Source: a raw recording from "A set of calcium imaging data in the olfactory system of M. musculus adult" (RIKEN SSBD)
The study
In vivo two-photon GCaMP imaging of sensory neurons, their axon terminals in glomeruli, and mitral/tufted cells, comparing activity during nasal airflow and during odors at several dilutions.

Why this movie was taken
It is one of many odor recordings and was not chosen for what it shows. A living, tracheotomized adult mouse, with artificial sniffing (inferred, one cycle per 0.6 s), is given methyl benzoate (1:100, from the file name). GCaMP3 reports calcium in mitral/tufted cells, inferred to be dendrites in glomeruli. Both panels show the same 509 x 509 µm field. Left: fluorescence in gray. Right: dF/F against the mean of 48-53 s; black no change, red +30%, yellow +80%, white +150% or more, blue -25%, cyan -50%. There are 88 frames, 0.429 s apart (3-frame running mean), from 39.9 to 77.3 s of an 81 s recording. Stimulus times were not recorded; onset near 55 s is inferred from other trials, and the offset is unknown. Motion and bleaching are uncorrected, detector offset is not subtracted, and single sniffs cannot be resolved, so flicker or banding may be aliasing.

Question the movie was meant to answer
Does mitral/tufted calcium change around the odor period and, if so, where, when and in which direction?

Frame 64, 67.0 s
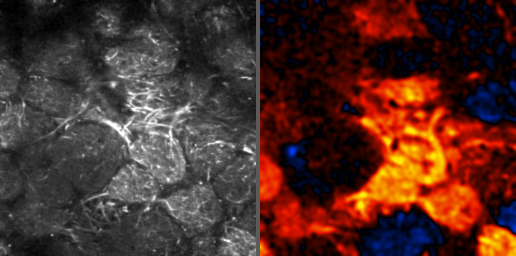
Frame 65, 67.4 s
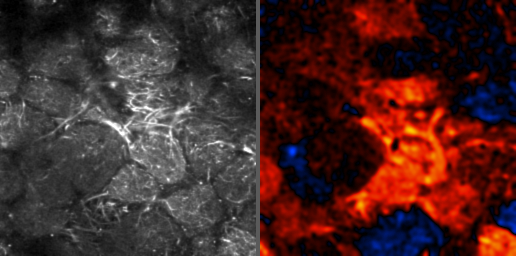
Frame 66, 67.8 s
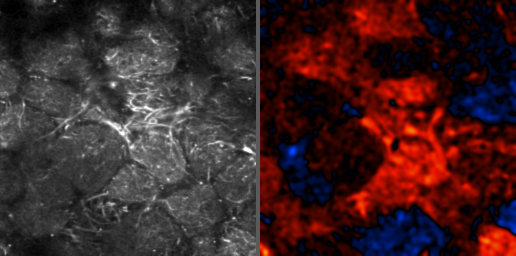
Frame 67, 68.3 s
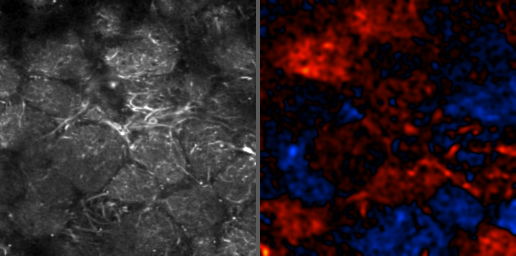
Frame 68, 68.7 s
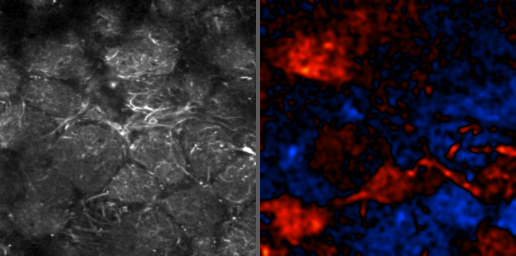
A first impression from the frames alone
One glomerular domain is excited by odor, falls, then re-excites for many seconds. The domain reaches nearly +60% at 55.8 s, decays, and falls to about +11-12% at the shared fall. It then climbs back to +30-35% near 70.8 s and is still +15-20% at 77.3 s. Slow GCaMP3 decay cannot produce a rise. This second phase outlasts the upper-left off response by more than five seconds, so two kinds of aftereffect exist, one transient and one persistent. Inference: persistent local excitation, slow odor clearance in a sensitive receptor after deep adaptation, or lasting disinhibition. It recurs in the other trials per the summary.

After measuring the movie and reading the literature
One glomerulus fires again after the smell stops
In one mouse, a single odor-processing area of the olfactory bulb responds to methyl benzoate, fades while the odor continues, and brightens a second time for many seconds just as neighbouring responses collapse, in three out of three recordings.

Methyl benzoate switches on much of this mitral/tufted field at about 55 s, and most driven glomeruli stay bright until they fall together at about 67.5 s. The lower-left area does something more. It peaks at +81%, sags to +26% during the odor, dips to +12% at 67.8 s, then climbs to +33% at 70.9 s and is still at +17% at the end. Trials 5 and 6 show the same, more strongly, so the second rise is there in 3 of 3 movies. The reader's observation holds; only its peak is understated.

Two measurements go against the simple story. When the surround is subtracted, the dip almost vanishes (13 to 8, 12 to 8, 10 to 9%), so most of that drop is shared with strongly driven neighbours. What remains is a deep fall early in the odor, a low plateau, and one new rise after the odor to 30, 38 and 40%. And the area is not wholly alone: a strip below it brightens to 9-12%, and a triangular central glomerulus has a short rebound in 3 of 3.

The rise itself is not made by processing or movement. Registration and another baseline leave it unchanged, a 1-px shift alters the area by 1.5% at most, and frame averaging can blur a rise but not create one.

Is it one glomerulus? Late pixels lie almost wholly inside the onset area, and all six parts rise in all trials, but late and onset patterns match at r 0.76-0.78 against 0.96-0.98 within each phase. Partly different dendrites, or a second glomerulus at another depth, are possible; I give one glomerulus about 75%.

The timing makes it an odor-offset response, if 67.5 s is odor offset, which is inferred. Its cause is untested. Release from inhibition and recovery of adapted receptor neurons facing residual odor both fit; the weak local dip slightly lowers the first. Blanks, sniff traces, doses and terminal imaging are all missing. Over three trials the onset shrinks (81, 73, 65%) as the rebound grows (33, 40, 44%), a lead only.

The claim of two kinds of aftereffect goes too far. Three domains were measured and halve in 0.9-1.7, 1.3-1.7 and more than 5 s; the lower-left is the longest, but three durations are not two classes.

OFF responses lasting seconds in mouse mitral/tufted glomeruli are in print (PMC13066794). What is left is one area that is both strongly ON and OFF, where that paper finds nearly separate sets. The likely source paper could not be read, and its Figure S4 may already plot these traces. I judge it a new case of a known kind: reproducible in one field, mechanism open.

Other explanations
(1) Release from bulb inhibition, about 40%. For: starts as strongly driven neighbours collapse; other domains also have OFF responses or undershoot. Against: more than 5 s to half is long for simple disinhibition; the local dip almost vanishes after surround subtraction, so there is no clear local 'inhibition then release' sequence. (2) Sensory adaptation or block plus residual odor, about 35%. For: deep onset-to-plateau fall (46 to 13% local, main), slow late phase, trial trend. Against: no terminal or odor measurement. (3) Persistent or feedback activity, about 10%: fits duration; untested. (4) Change of sniffing, airflow or arousal, about 6%: no traces; selectivity argues against it. (5) Movement, depth or vessel change, about 3%: thin bright edges at the right after odor suggest some tissue change; registration, 1-px simulation and domain shape argue against it for this area. (6) Overlapping second glomerulus or depth, about 25%, compatible with 1-3. For: onset-late map r only 0.76-0.78 against 0.96-0.98 within phase; NMF puts most of the plateau in one component and the late phase in another (0.37 vs 0.11 plateau, 0.01 vs 1.0 late, main); an adjoining streak with an equal onset response does not rebound. Against: six sub-regions share onset, dip and rise; the streak and neighbours contaminate the NMF box.

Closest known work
Nearest: PMC13066794 (opened): GCaMP6f in mouse mitral/tufted dendrites; glomerular OFF responses that persist for seconds, with ON and OFF sets distinct and anticorrelated. Same: signal, OFF responses, persistence. Left as new: one area strongly both ON and OFF, with the OFF peak above its late-odor plateau, in 3 trials of one mouse with artificial sniffing (inferred).
PMC3578271 (opened): OFF responses in juxtaglomerular neurons (3%) and 2% of responding glomerular regions, with latency following stimulus duration; described as transient, no ON plus long rebound in the passages read.
PMC8474650 (opened): diverse mitral/tufted time courses not seen in sensory input; output adapts more than input. The figure on heterogeneity was not visible and could include such a case.
PMC4585128 (opened): habituation after 30 s odor attributed to sensory-neuron adaptation, the opposing view on mechanism.
PMC8059884 (opened): glutamate signals that return slowly after offset; no second rise in the passages read.
PMC3610170 (opened): apparent offset responses from sniff bursts in awake mice.
PMC6397952 (opened; abstract): some mitral/tufted cells respond to falling concentration.
PMC5890244 (opened) and PMC8369031 (opened): no matching passage found.
PMC3761593 (Patterson 2013 odor afterimage): not in the open collection. Matsumoto 2009, odor-induced persistent discharge: seen only as a citation in a check.

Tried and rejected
Motion: global and local registration, 1-px simulation, registered traces; too small. Baseline choice: 40-47 s instead of 48-53 s gives the same. Slow indicator decay: reference glomeruli fall with tau 0.1-0.4 s, and decay cannot rise. General late brightening: the surround ring reaches only 3-5% late, though the strip below reaches 9-12%. My first draft said neighbours do not share the rise; that was too strong and is withdrawn. It also read the dip as a local event; surround subtraction does not support that. Its late time constant was model-dependent and is withdrawn.
Processing: the 3-frame mean blurs timing by about 0.4 s and makes the dip shallower, but cannot make a 2-3 s rise; the 4 um blur is far smaller than the domain; detector offset scales amplitudes only; the excerpt ends at 77.3 s so the end of the late phase is unseen. Single-plane imaging mixes light from other depths, which bears on the dip and on whether one glomerulus is seen. The first registration script failed and was rerun in a check. The last search was refused at the limit.

